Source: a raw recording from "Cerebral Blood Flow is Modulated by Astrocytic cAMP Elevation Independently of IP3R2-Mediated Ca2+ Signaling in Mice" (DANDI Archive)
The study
The authors ask whether raising cAMP in mouse cortical astrocytes changes blood vessel diameter, and whether this needs calcium release through IP3R2. bPAC, an enzyme that makes cAMP under blue light, was expressed in astrocytes by AAV; control mice, IP3R2 knockouts, startle and whisker stimulation are comparisons.

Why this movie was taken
It is one of many recordings, from the control group for the bPAC mice; it was not chosen for what it shows. Female, 12 weeks, awake; the metadata name an Itpr2 mutant strain, but the caption says only control, so genotype is unsure. Somatosensory cortex from above, one-photon macroscope; albumin-mScarlet labels plasma, so surface vessels are bright. Left: fluorescence. Right: smoothed change from the first 14 s, -5% (black) to +5% (white), mid-grey none; bright lines on both walls mean widening, dark lines narrowing, one of each movement. Blue light 14.2-15.2 s; its camera leak can dim all vessels. Excerpt 0-89.4 s, 150 frames 0.6 s apart, each averaging three raw frames. Small sideways shifts were corrected and broad brightness changes divided out; slow, even vessel brightening can come from background bleaching. Scale not recorded; orientation may be altered.

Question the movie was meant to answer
In a control mouse, do surface vessels change in width or brightness around a blue-light pulse, and if so when and where?

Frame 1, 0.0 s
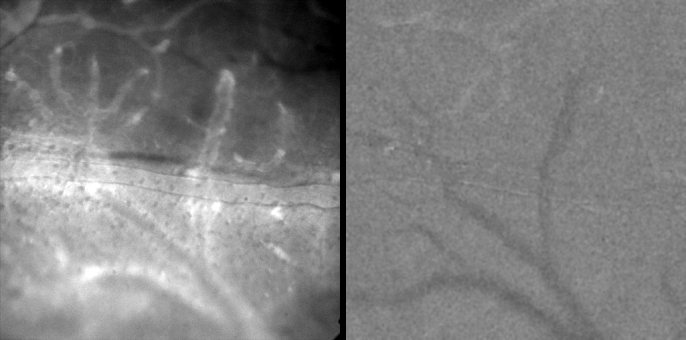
The surface vessels of the somatosensory cortex carry albumin-mScarlet in their plasma, so the signal reports where plasma is and how much lies in the light path. Pial arteries feed penetrating arterioles, and veins collect the returning blood. Smooth muscle sets arterial tone, while astrocyte endfeet ensheathe vessels entering the tissue. In other work, neurons, astrocytes and arousal all adjust this tone, and awake arteries also oscillate spontaneously.

The coming blue pulse would raise astrocytic cAMP where bPAC is present. This control animal therefore tests what light, arousal and ongoing vasomotion do without that drive, although its genotype is uncertain.

The network is now close to its resting average. Broad vessels converging below the bright band, and one that crosses it, carry up to half a percent less signal than their first-14-s mean. The deficit fills their width rather than marking paired walls, so narrowing is not shown. The converging vessels and the lower arc are darker inside than along at least one margin, so their blood probably absorbs light as well as carrying label; in other work, blood in surface vessels absorbs light and dims the fluorescence beneath (PMC12119086). Less plasma, or more red cells or blood, could therefore lower the signal, as could background bleaching, which makes early frames look dim. The thin bright line along the band probably reflects slight brain movement. Convergence hints at veins, but flow direction, and so vessel type, cannot be read here.

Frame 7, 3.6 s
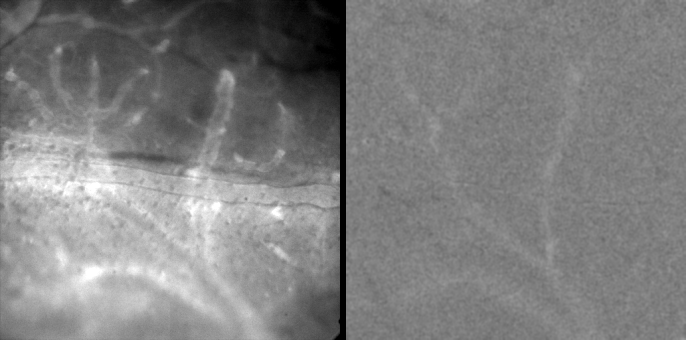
The large vessels are fluctuating around rest before any light, rather than shifting to a new tone. Their plasma signal rose from its initial deficit to near the mean by 0.6 s, dipped again at about 1.8 s, recovered, and is now slightly above the mean in the vessel crossing the band and, more faintly, in the converging trunks. This back-and-forth argues against background bleaching as the main cause of the early deficit, because bleaching would drift one way.

The change fills the vessels' width without paired wall lines, so it suggests small swings in plasma content or blood volume, not resolved dilation. Breathing, small movements that alter venous pressure, or slight focus shifts could probably do this within a second.

One thin, winding line to the left of the converging trunks behaves differently: it stayed dim from about 1.2 to 3.0 s and is now fading. It could be a small vessel briefly losing volume through spontaneous vasomotion, but a single line does not establish narrowing.

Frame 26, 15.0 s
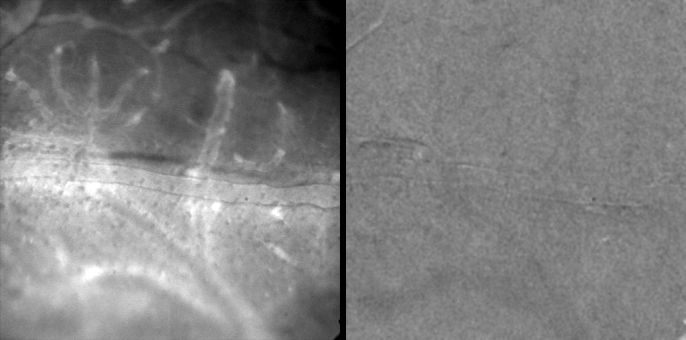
The converging vessels keep gaining and losing plasma signal around rest, and their largest swing so far comes before the light. The albumin-mScarlet signal sits near its mean at 5.4 and 9.6 s and falls across the width of the band-crossing vessel at 11.4 s. By 13.2 s it has risen together in that vessel, the trunk it joins and the lower arc. Because the connected branches brighten as one tree, they probably share a change in blood volume or pressure, as draining veins would with breathing or body movement. Changing haematocrit could also contribute. Without paired wall lines, widening is not resolved.

At 15.0 s, during the blue pulse, the tree is back near its mean, with the lower arc and crossing vessel slightly dim. This drop is no larger than the spontaneous ones, and camera leak could add to it, so it is not evidence of constriction. Light-and-dark edges along the band, strongest at its left end, suggest slight brain movement, perhaps from a small shift by the awake mouse.

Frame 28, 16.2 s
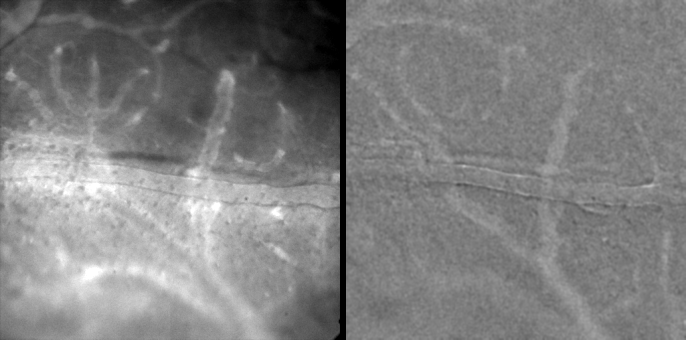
The surface network is brightening within about a second of the light ending. At 15.6 s the trunk and crossing vessel are already above their first-14-s mean, as are the distant arcade and a thin vessel above the band's right side. By 16.2 s the crossing vessel, the oblique tributary and the trunk brighten clearly as one connected tree. The lower arc, which rose with the tree at 13.2 s, stays near rest, so this is not a uniform recovery from camera leak.

The trunk gains about 0.8% from 15.0 s, no more than it gained just before the pulse; the crossing vessel above the band gains about 0.9%, slightly more than in any earlier swing. The change spans vessel widths without resolving dilation. Because the larger lumens are relatively dark, fewer red cells or less blood in the path could brighten them as well as more plasma. Arousal or movement as the mouse notices the light, or another spontaneous swing, could drive this. In two other control recordings, one from this mouse, pial arteries show paired wall lines at about this time, so dilation near the pulse does not require bPAC; in this mouse it also occurred before the light. Opposite light and dark lines along the band have sharpened, so some brain movement accompanies the change.

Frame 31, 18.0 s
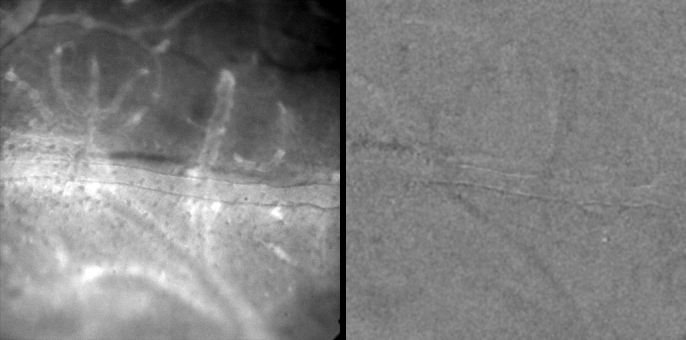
The vessel tree loses its extra signal over about 1.2 s, so the rise after the light was a brief swing rather than a new vascular tone. The band-crossing vessel, oblique tributary and common trunk are still clearly bright at 16.8 s, when the trunk reaches about 0.9% above its mean, and the lower arc faintly joins them. By 17.4 s the tributary and upper crossing vessel are back at rest, while the trunk keeps about a third of its gain. At 18.0 s the tributary and upper trunk lie slightly below their resting mean.

The distant arcade moves the other way: it brightens at 17.4 s, just as the tree fades and two winding fine vessels above the band are briefly dim. One shared brightness or focus change would not do this. A passing change in venous pressure, blood volume or haematocrit, perhaps after a movement or a brief change in arterial tone, remains plausible for the tree.

No paired wall lines show widening or narrowing. Thin lines along the band persist, so a small brain displacement outlasts the swing.

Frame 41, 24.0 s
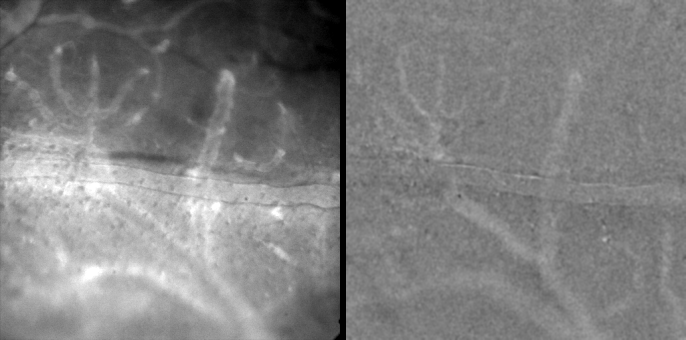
The vessel tree brightens twice more, and the second swing, about nine seconds after the light, is led by the smaller vessels. Signal returns to the oblique tributary, trunk, crossing vessel and fan's stem by 19.2 s, fades through 21.0 s, and is near rest at 22.2 s. At 23.4 s the distant arcade, its descending branch, the fan of fine vessels and a thin vessel above the band's right side are clearly bright while the crossing vessel is still near its mean. At 24.0 s the tributary, trunk, lower arc and crossing vessel brighten as the arcade fades; the tributary reaches about 0.7%, its largest gain so far.

Similar swings before and well after the pulse weaken the case for a light response. Small vessels changing first would fit a spontaneous change in arterial tone followed by the veins, but no vessel type is shown. The change is full-width, so widening is unresolved.

The band also brightens between its edges at 21.0 s, while most of the tree fades. It may therefore contain plasma, perhaps as a dural vessel, rather than being only a fixed structure; its sharp edge lines still suggest movement.

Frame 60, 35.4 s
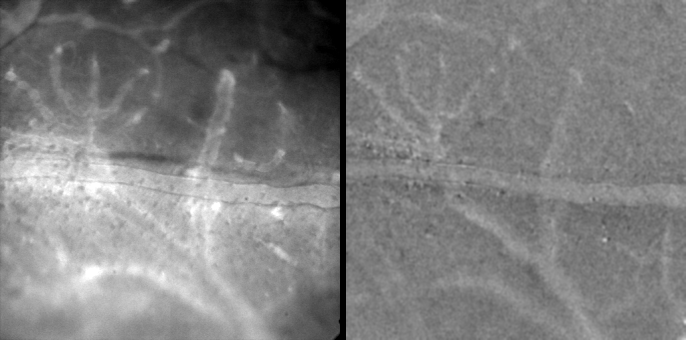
The vessel network goes through several swings about three to six seconds apart, and its branches vary partly independently. The crossing vessel and trunk return to rest by 25.2 s while the fan of fine vessels stays bright. At 26.4 s the fan, its stem and the oblique tributary brighten strongly together, but the upper crossing vessel gains little. The band brightens between its edges at 27.6 s as the tributary starts to fade. After a low at 29.4 s, when the distant arcade is bright, the tributary, trunk and crossing vessel peak at 30.6 s. A partial rise follows at 33.0 s, and by 35.4 s most branches, the fan and the band are bright again.

This mismatch weakens the earlier idea that shared pressure alone moves the tree. At 31.8 s a thin bright streak runs along one side of the trunk in line with the crossing vessel. Streams of differing haematocrit lying side by side after a junction could do this, as could a small shift.

The band's full-width gains support a large plasma-filled vessel, perhaps dural. Peaks in the tree remain full-width, so dilation is unresolved, and its repeated return near rest argues against a sustained light response.

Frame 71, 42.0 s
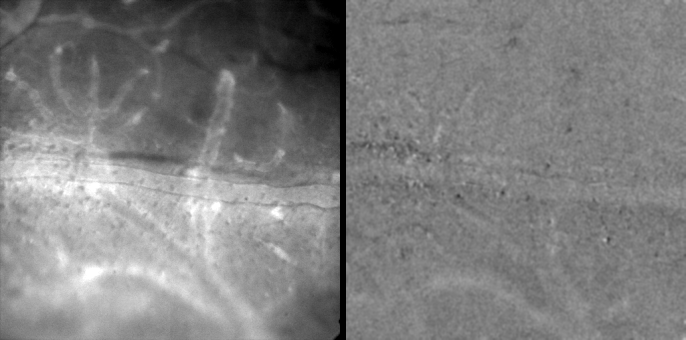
The large vessels and the band brighten together, then the tree swings once more before settling near rest. At 36.0 s the fan, oblique tributary, crossing vessel, trunk and lower arc are all strongly bright; by 36.6 s the fan and upper crossing vessel are fading while the trunk, arc and band reach their peak, about 1% for the trunk and band. This staggered, shared peak fits changing venous volume or haematocrit.

The distant upper arcade brightens most at 37.8-38.4 s, in the gap between swings, and the trunk rises again at 39.0 s. The arcade therefore precedes the next tree rise rather than simply trailing the last one. Its thin branches could be arterioles briefly dilating, but they show no resolved paired wall lines. The band's edges sharpen from 37.8 s with adjacent light and dark lines, which points to brain movement rather than widening. Those lines persist at 40.8 s after the arcade has faded, so displacement alone probably does not explain the arcade signal.

By 42.0 s only the lower arc, trunk and band keep a faint excess, so there is still no sustained response to the light.

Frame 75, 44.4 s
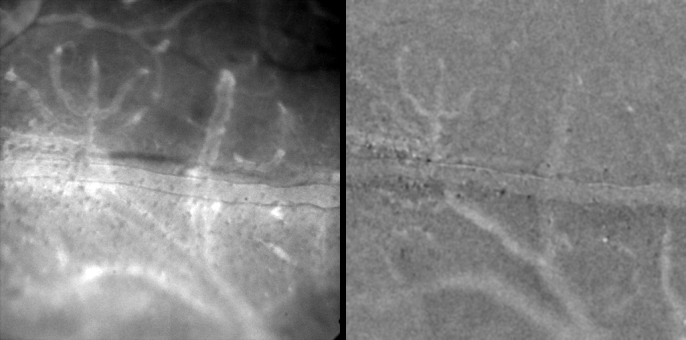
The network brightens again from near rest, and this time its fine and peripheral branches clearly lead the large vessels. The oblique tributary and band-crossing vessel lie about 0.3% below their mean at 42.6 s. By 43.2 s the fine fan and a thin vessel at the far right, below the band, brighten, while the band darkens between its edges to its lowest level so far. The distant arcade peaks at 43.8 s as the band recovers. At 44.4 s the tributary, trunk and lower arc brighten clearly, the tributary by about 1%, and the arcade has already faded; the crossing vessel gains less.

The arcade also brightened just before the tree rises at 24.0 and 39.0 s, so this order recurs. In awake mice, vasomotion at 0.05-0.25 Hz passes from arteries to veins with a delay of about 0.3 s (PMC12361817). The arcade could be arterial and the tree venous, although neither has been identified. The band darkening while the fan brightens shows it follows its own course.

The change spans vessel widths without paired wall lines, so dilation is unresolved. Some 29 s after the light, this looks like continuing spontaneous fluctuation.

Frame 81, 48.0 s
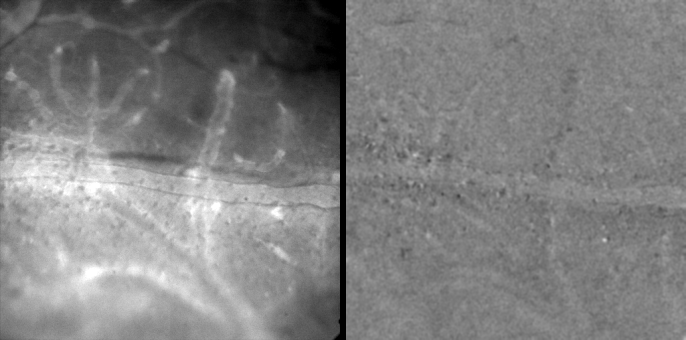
The branches exchange brightness before the network settles. The oblique tributary and trunk hold their peak at 45.0 s while the band is near rest. By 45.6 s the tributary has faded and the band is brightening; the band is strong at 46.2 s as the fine fan and far-right vessel return. The tributary, trunk and lower arc peak again at 46.8 s, then the tree fades by 48.0 s while the band and fan's stem stay raised.

The fine winding vessel to the left of the tributary carries a short bright stretch along its arch at 45.0 s that has moved further along by 45.6 s and is gone at 46.2 s. Plasma-rich, cell-poor blood passing through would do this, so the case for haematocrit variation grows. Successive filling of adjacent segments remains possible.

The two tree peaks lie 2.4 s apart, fast but close to the pace of earlier swings. Single breaths, about 2.5 per second in resting awake mice (PMC6893036), would largely be averaged out within each frame. One-sided dark lines along the upper arcade and band suggest slight movement, and no sustained dilation is resolved.

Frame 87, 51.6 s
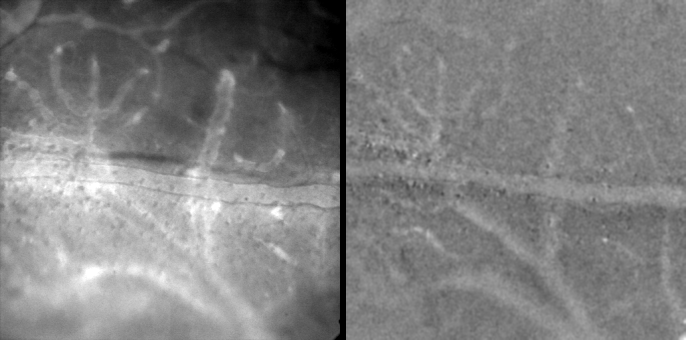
The vessel network brightens in two waves, and the second recruits more branches. At 48.6 s signal rises in the band and the fine fan. By 49.2 s the band has faded while the oblique tributary, trunk and lower arc brighten; the trunk, arc and crossing vessel are nearly back at rest by 50.4 s. From 51.0 s the band and tree rise together, and by 51.6 s the band-crossing vessel and some distant upper branches have joined them. The band's changing timing relative to the tree again argues against one uniform brightness or focus change, and fits local shifts in venous volume or haematocrit.

One fine, winding vessel left of the tributary keeps its own pace: it appears faintly at 49.8 s, persists while the tributary fades, then strengthens through 51.6 s. At 51.0 s the gain lies mainly on its arch, and by 51.6 s the brightest part has spread further along. This resembles the moving stretch seen there at 45.0-45.6 s, so passing plasma-rich blood fits better than an arteriole relaxing along its length. Such waves, over 33 s after the pulse, look like ongoing spontaneous fluctuation.

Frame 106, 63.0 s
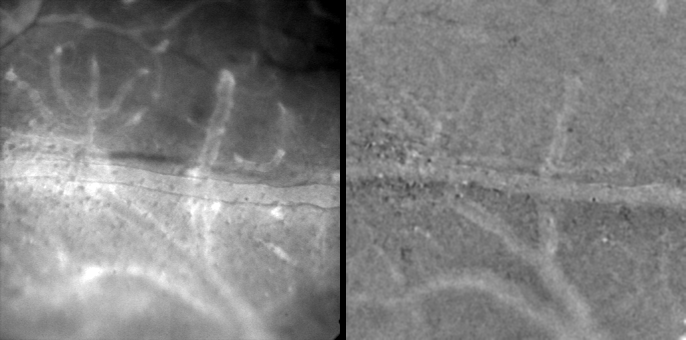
The vessel tree goes through two strong swings, then stays bright for longer, with the crossing vessel gaining most. The tributary and trunk peak at 52.8 s, fall by 53.4-54.0 s while the lower arc lags, and peak again at 56.4 s; both times they reach about 1%. The distant arcade brightens at 54.0 s, in the gap between them. By 58.2 s the tributary, arc and upper crossing vessel are almost at rest. The tree then builds again and stays raised from 60.0 to 63.0 s, and the crossing vessel below the band reaches about 1.2% at 61.2 s.

Venous volume or haematocrit may have shifted, but the tissue between vessels also looks slightly darker, so background bleaching could contribute. The crossing vessel's uneven gain still suggests local changes in blood content. The arcade brightens again at 61.8 s. Sharp light and dark lines along the band at 61.2 s show that movement accompanies the peak, so clear widening remains unproven.

The fine winding vessel loses most of its gain by 53.4 s, so its rise was another transient. Coming over 40 s after the pulse, the new peak is hard to attribute to light.

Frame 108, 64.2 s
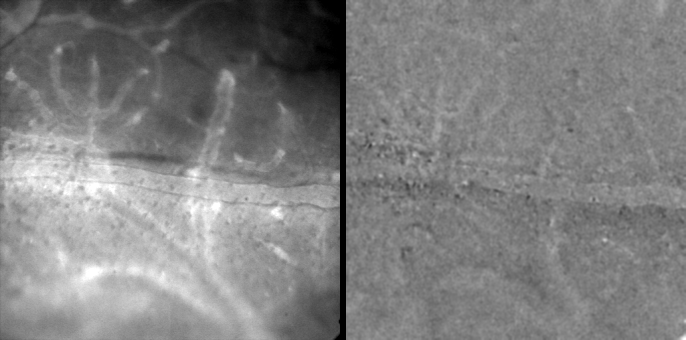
The large vessels give up most of their extra plasma signal in little over a second, so the plateau described at 63.0 s was not a lasting upward drift in venous volume or plasma fraction. The oblique tributary empties first, falling almost to its resting mean by 63.6 s, while the crossing vessel below the band and the trunk it feeds stay bright. By 64.2 s these and the lower arc are only faintly raised. One tributary fading ahead of its neighbour again fits differing haematocrit or flow, rather than one shared pressure change.

Bleaching cannot reverse this fast. The tissue beside the tributary loses its darkness as the vessels dim, so that darkness was probably partly a by-product of dividing out broad brightness.

The fine fan dips at 63.6 s and faintly returns at 64.2 s, out of step with the large vessels. The band keeps a slight excess with its edge lines, and no wall movement is resolved.

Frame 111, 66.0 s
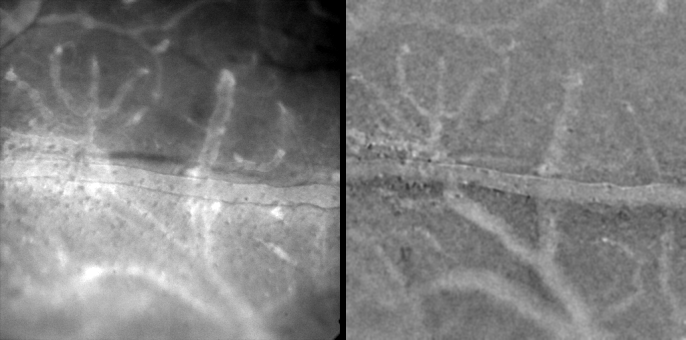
The vessel network goes from near rest to one of its strongest and most widespread peaks within about 1.8 s. Signal first returns partly to the oblique tributary, trunk, lower crossing vessel and fan at 64.8 s. By 65.4 s the band brightens, and the distant arcade, its descending branch and a thin vessel above the band's right side are clearly bright, while the crossing vessel above the band is still near rest. At 66.0 s the tributary, trunk, lower arc, crossing vessel and fan all brighten, the first two by about 1.2%, just as the descending branch and thin vessel weaken.

These small vessels peak just before the large ones, as they did near 24, 39 and 44 s. A spontaneous change in arterial tone reaching the veins a moment later would fit, with venous volume, haematocrit or light absorption then altering the tree's signal; the small vessels have not been shown to be arteries. Staggered timing argues against focus change alone. The band's light upper and dark lower edges suggest a brain shift, perhaps with the mouse moving. The change is full-width, so dilation remains unresolved, and a peak 51 s after the pulse looks spontaneous.

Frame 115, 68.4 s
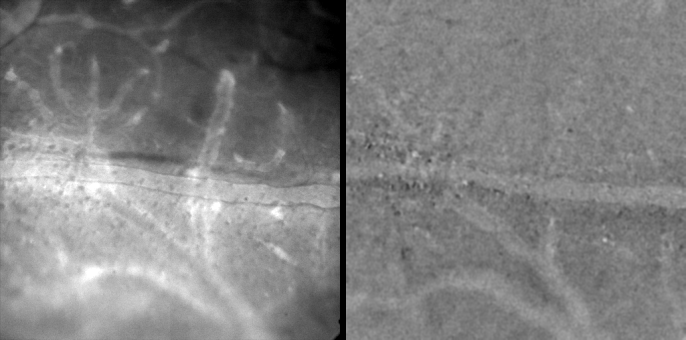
The vessel network gives up its widespread peak in stages, with the distant fine branches fading before the large vessels. By 66.6 s the distant arcade and the fan's outer branches have dropped, while the trunk, lower arc and crossing vessel are at their brightest, about 0.8-1.2%. The upper crossing vessel then fades through 67.8 s. By 68.4 s the tributary and arc keep only a faint excess, but the trunk and band still hold half or more of theirs.

The small distant vessels both brightened and faded first in this cycle, which supports a change passing from them toward larger, probably venous, vessels, although vessel identity and flow direction remain unproven. Below the band, the crossing vessel keeps a thin bright streak while its part above has nearly returned to rest; uneven haematocrit across the stream, or a slight shift, could leave this.

The band's light upper edge softens by 67.2 s, so part of the brain displacement has probably relaxed. The fall within about 2 s again resembles a transient spontaneous swing, with no resolved wall movement.

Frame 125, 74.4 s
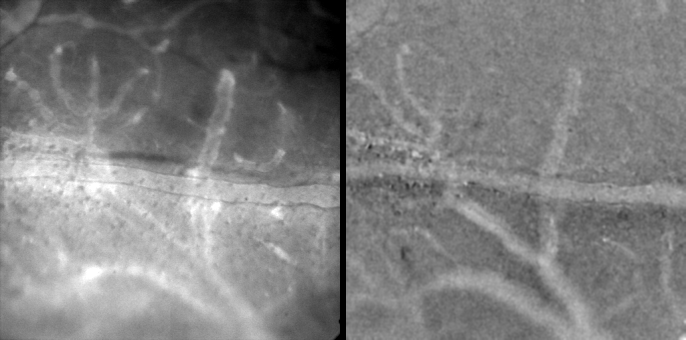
The vessel network goes through three more swings, and the last favours particular branches. Signal rises in the band, oblique tributary, trunk, lower arc and crossing vessel by 69.6 s, peaks around 70.2 s, dips at 71.4 s, peaks again at 72.0 s and falls to a partial low at 73.2 s. The distant arcade brightens in each gap, at 71.4 s and again by 73.8 s, just before the tree rises. This keeps the small-before-large order seen near 66 s.

At 74.4 s the trunk reaches about 1.4%, its highest so far, and the tributary brightens widely around a brighter core. Two left-hand branches of the fan brighten with it while their neighbours barely change. Such selectivity probably reflects differing haematocrit or flow between streams, though slight movement could sharpen lines.

The thin streak in the crossing vessel below the band persists throughout, so a lasting small displacement now explains it better than passing plasma. No paired walls resolve dilation, and nothing ties these late swings to the light.

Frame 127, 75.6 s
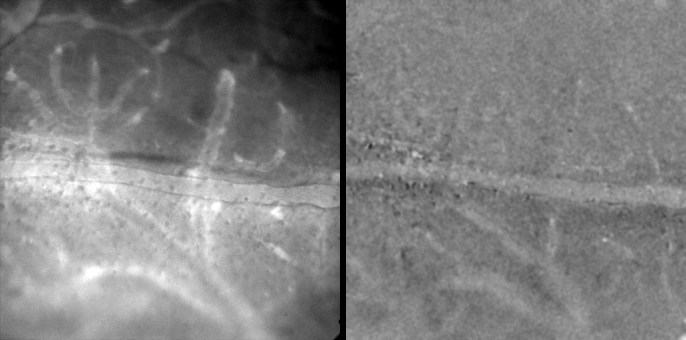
The vessel network dims again within about 1.2 s, and the fine branches lead. By 75.0 s the two favoured fan branches have lost much of their extra signal and the crossing vessel above the band is fading, while the trunk and lower arc are still bright. The oblique tributary has already lost its bright core. By 75.6 s the fan's branches and upper crossing vessel are close to rest, and the tributary, trunk and arc are down to about 0.4-0.5%, as at the previous low.

This repeats the small-before-large fading near 67 s, which would fit a change in blood volume or haematocrit passing toward the veins, though the fan stayed bright as the trunk dimmed near 25 s. A thin vessel above the band's right side brightens as the tree dims, as small distant vessels did in earlier gaps, so one uniform brightness or focus change is again unlikely to explain everything.

The band stays raised, and the streak in the lower crossing vessel outlasts another fall, supporting a small lasting displacement. No paired wall lines appear, so neither narrowing nor a late light response is shown.

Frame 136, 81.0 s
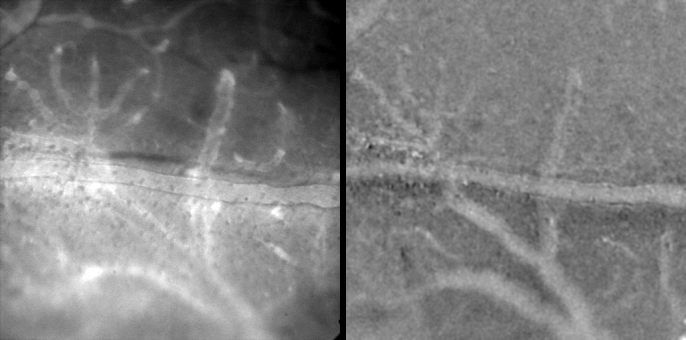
The vessel network brightens twice more, and the second wave reaches further. Signal rises through the oblique tributary, trunk, lower arc and band by 76.8 s, then ebbs through 79.2 s without the tributary and trunk fully returning to rest. At that low point, the distant arcade and right-hand fan branches brighten, again just before the tree rises. By 81.0 s the tributary and trunk reach about 1.2-1.3%, and the arc brightens with the crossing vessel on both sides of the band and the fan's left branches.

The fan's stem and the tributary now brighten up to opposite sides of the band, so they are probably one vessel passing beneath it. That would place the band in a separate, overlying layer, perhaps the dura.

The fine winding vessel left of the tributary now brightens soon after each tree peak, so it is not wholly independent, though it is slower to fade. Shared volume or haematocrit swings probably continue. The incomplete fall at the low points may reflect a raised baseline or bleaching, and widening remains unresolved.

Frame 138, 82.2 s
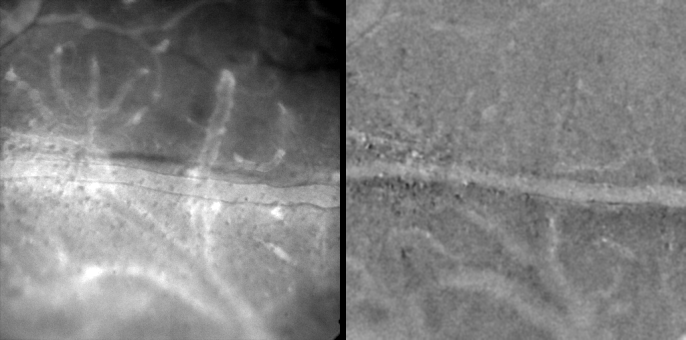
The vessel tree briefly reaches a still higher peak, then drops most of its extra signal within about 0.6 s. At 81.6 s the trunk is about 1.5% above its mean, its highest so far, and the oblique tributary, lower arc and crossing vessel are bright, although the fan's outer branches are already weakening. By 82.2 s the tributary, fan and upper crossing vessel are near rest, and the trunk and arc keep about half a percent. Such a fast, shared loss would fit venous volume or haematocrit, although a brief arterial change could drive it.

The fine winding vessel left of the tributary stays bright as the tree dims, in keeping with its slower course. A thin vessel above the band's right side also reappears, as it did at the 75.6 s low.

The distant arcade has a dark edge at 81.6 s, while the tree is bright, and brightens at 82.2 s as the tree falls. This is the same opposition seen in earlier cycles, so the dark moment is probably part of that alternation, with slight movement sharpening its edge; narrowing is not resolved.

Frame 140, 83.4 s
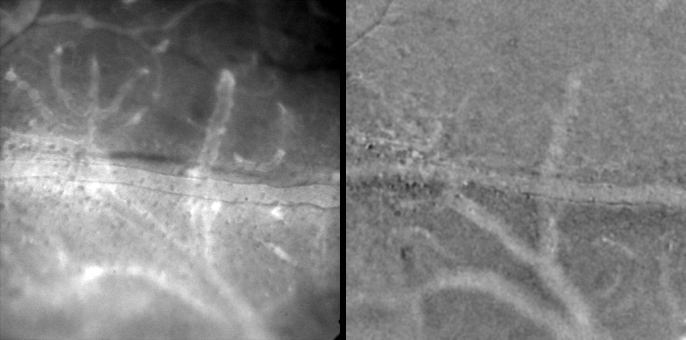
The vessel tree brightens again within about 1.2 s of its fall. At 82.8 s signal rises in the fan together with the oblique tributary, trunk, lower arc and the crossing vessel on both sides of the band, just after the arcade's brightening at 82.2 s. By 83.4 s the fan's branches have weakened, yet the trunk and crossing vessel have risen further, the trunk to about 1.35%.

If the fan and tributary are one vessel, as suggested at 81.0 s, this order would fit a stretch of altered blood, richer in plasma or poorer in red cells, moving from fan to trunk. The crossing vessel brightens at the same time as the tributary here, so a shared pressure or volume change remains equally possible.

The band weakens as the tree brightens, which argues against a single brightness or focus change. The fine winding vessel barely changes, supporting its separate timing. The change spans vessel widths without paired wall lines, so dilation remains unresolved. Such fast cycling 68 s after the pulse looks spontaneous.

